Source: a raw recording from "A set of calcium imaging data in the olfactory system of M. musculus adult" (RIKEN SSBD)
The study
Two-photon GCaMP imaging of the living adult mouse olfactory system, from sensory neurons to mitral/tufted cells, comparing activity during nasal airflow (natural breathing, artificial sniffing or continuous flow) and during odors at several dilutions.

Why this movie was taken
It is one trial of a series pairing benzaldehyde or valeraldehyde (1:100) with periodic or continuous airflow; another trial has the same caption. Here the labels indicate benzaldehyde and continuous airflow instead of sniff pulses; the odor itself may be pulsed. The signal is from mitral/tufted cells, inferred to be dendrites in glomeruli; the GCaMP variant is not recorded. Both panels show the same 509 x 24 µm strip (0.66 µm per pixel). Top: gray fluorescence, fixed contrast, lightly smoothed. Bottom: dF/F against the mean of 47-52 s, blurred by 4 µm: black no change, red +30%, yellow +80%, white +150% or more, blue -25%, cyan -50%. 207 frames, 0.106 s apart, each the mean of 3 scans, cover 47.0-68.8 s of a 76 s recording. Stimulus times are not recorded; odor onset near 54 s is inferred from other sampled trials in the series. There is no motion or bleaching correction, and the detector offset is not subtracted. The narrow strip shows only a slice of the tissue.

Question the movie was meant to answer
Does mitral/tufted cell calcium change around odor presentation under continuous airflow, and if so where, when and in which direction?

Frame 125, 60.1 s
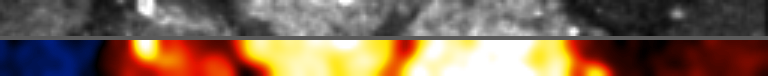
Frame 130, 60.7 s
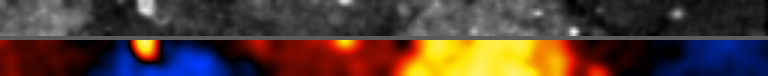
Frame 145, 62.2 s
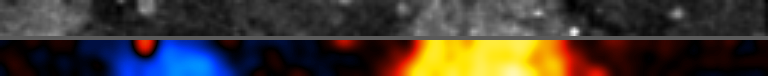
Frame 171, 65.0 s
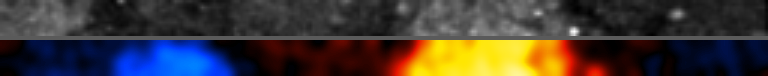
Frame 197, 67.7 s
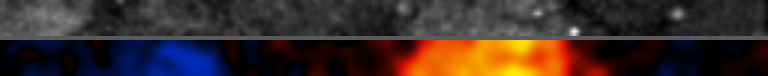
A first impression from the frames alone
Calcium re-rises after the last pulse and holds a plateau at the level of the earlier inter-pulse floor. Frames: the tufts fall to about +75% after the tenth pulse, climb back to almost +100% by 61.0 s, stay near +80% to 65 s and are still near +50% at 68.8 s. The adjacent glomerulus reaches baseline by 61.0 s. The early plateau is close to the floor this glomerulus held between pulses (+80-90%), as if a steady component built during the train, carried the phasic peaks, and simply continued when they stopped. Inference: the response may be a persistent drive plus pulse-locked volleys, with the small dip being brief post-volley inhibition. Lingering odor on a high-affinity receptor, slow receptor shut-off or recurrent tuft excitation could sustain it. Slow indicator decay cannot explain a re-rise.

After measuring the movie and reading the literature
One smell glomerulus stays active after odor ends
After a six-second train of benzaldehyde pulses stops, the calcium signal in one glomerulus of the mouse olfactory bulb dips, climbs back within about half a second and stays high for at least eight seconds, while an equally well-driven neighbour switches off at once; this was seen in three of three benzaldehyde trials and in none of three valeraldehyde trials, all of the same strip of tissue.

The cause could not be tested: no axon signal, odor measurement or nasal flush exists in these files. What is seen is that one benzaldehyde-driven glomerulus does not switch off when the odor train ends. In movie 121 it follows ten pulses 0.60 s apart, falls to +75% after the last, climbs to +99% within about half a second, and declines to +55% by 68-68.8 s. A neighbour driven at least as strongly is at baseline by 61 s. The plateau appears in 3 of 3 benzaldehyde trials and 0 of 3 valeraldehyde trials of the same strip: one glomerulus, apparently one animal.

The movie's processing is unlikely to produce it. Averaging three scans and blurring by 4 um cannot create a difference lasting 8 s between neighbours; colour clipping was undone from the gray panel; motion and duplicates were checked. A strip in one plane hides most of the glomerulus, and the excerpt ends before the plateau does.

The first reader's picture, a steady drive carrying phasic volleys, is partly supported. In 2 of 2 continuous-flow trials the component that does not follow the neighbour grows from about 20 to 60-69 points during the train, above control pairs (at most 29). In the periodic trial it is 8-33, close to controls, so build-up is not shown there. 'Simply continued' is too strong: the plateau starts about 10-20 points above the last troughs, and in trial 123 the signal dips to 41 before rising to 90.

I favour a persistent, probably peripheral, drive (about 55%, inferred). The plateau decays with a time constant of 12-14 s under continuous flow (two trials) and hardly at all under periodic flow (one trial), as clearance by airflow would predict. Clean sniffs lower it in 11 of 11 cycles, which argues against odor trailing in the inhaled air. Against simple high affinity, this glomerulus starts 0.02-0.04 s after its neighbour in 3 of 3 trials. A self-sustained bulbar state (about 20%) remains open.

The less expected part is the sniff inversion after benzaldehyde in trial 123: all three activated regions change sign (11/11, 11/11, 9/11 cycles), the three others do not (0/11), and nothing comparable follows valeraldehyde. It includes a glomerulus without a plateau, is weak and fading there, and rests on one trial.

Prolonged post-odor input to glomeruli is known (PMC8059884), and papers on persistent mitral discharge and odor afterimages were seen only as references. The likely source paper could not be read. I class the plateau as a new case of a known kind.

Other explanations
1. Self-sustained bulbar excitation, about 20%. For: sniff-locked lowering could be airflow-recruited inhibition. Against: no direct evidence; odor specificity and flow dependence fit the periphery at least as well. Not excluded.

2. Trailing odor in the air line, about 10%. Against: in periodic trial 123 trailing odor should arrive with each sniff and raise the signal, but all 3 benzaldehyde-activated regions go down at the sniff (G4 11/11, G2 11/11, G3 9/11 cycles), and G3 is at baseline. Not excluded under continuous flow.

3. Release from lateral inhibition as the sole cause, about 10%. It can explain the trough-to-plateau rise (41 to 90 in 123), not 8 s of elevation. G2 suppression is not its partner: in 123 G2 rebounds by about 64 s while G4 stays.

4. Slow or saturated indicator, under 2%. The signal re-rises; G3 clears in about 0.6 s; G4 itself is back at 1-4 points after valeraldehyde, though from much smaller peaks.

5. Motion, focus, display, averaging or excerpting, under 3%. See the checks in checks and the three-trial repeat.

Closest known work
- PMC8059884 (opened in part): nearest paper opened. Same: mouse glomeruli, mitral/tufted dendrites, odor- and glomerulus-specific dynamics, including 'prolonged increases that returned slowly to baseline after odorant offset' in glutamate input. Left as new: the same glomerulus followed under continuous and periodic flow, the trough and re-rise in calcium, and the sniff inversion (not described in the passages read).
- Matsumoto et al. 2009, J Neurophysiol 101:1890, 'Odor-induced persistent discharge of mitral cells in the mouse olfactory bulb' (not opened; reference in a check, not found). By title the closest phenomenon.
- Patterson et al. 2013, PMC3761593, odor 'afterimage' (not openable).
- PMC13066794 (opened in part): mitral/tufted glomerular calcium after odor, but its OFF pattern is anticorrelated with ON. Here it is the same glomerulus with the same sign.
- PMC6597857 (opened in part): mitral responses to one inhalation can outlast any sensory input; a shorter time scale.
- PMC7378796 (opened in part): sniff-locking of receptor and projection neurons; no post-odor inversion in the passages read.

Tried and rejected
- Indicator decay, clipping, duplicate frames, lateral motion and background drift as explanations.
- Residual odor in the sniffed air, by phase and by cycle count, for periodic flow only.
- A 1.67 Hz rhythm in the plateau under continuous flow: none that is consistent (z 0.6-2.6), though the same fit finds odor pulses at z 25-28.
- Higher affinity shown by earlier onset: G4 lags G3 in 3 of 3 trials.
- Tonic build-up in trial 123: not above controls by a useful margin.
- G4 causing the G2 suppression.
- Plateau equal to the earlier floor: it starts about 10-20 points higher.

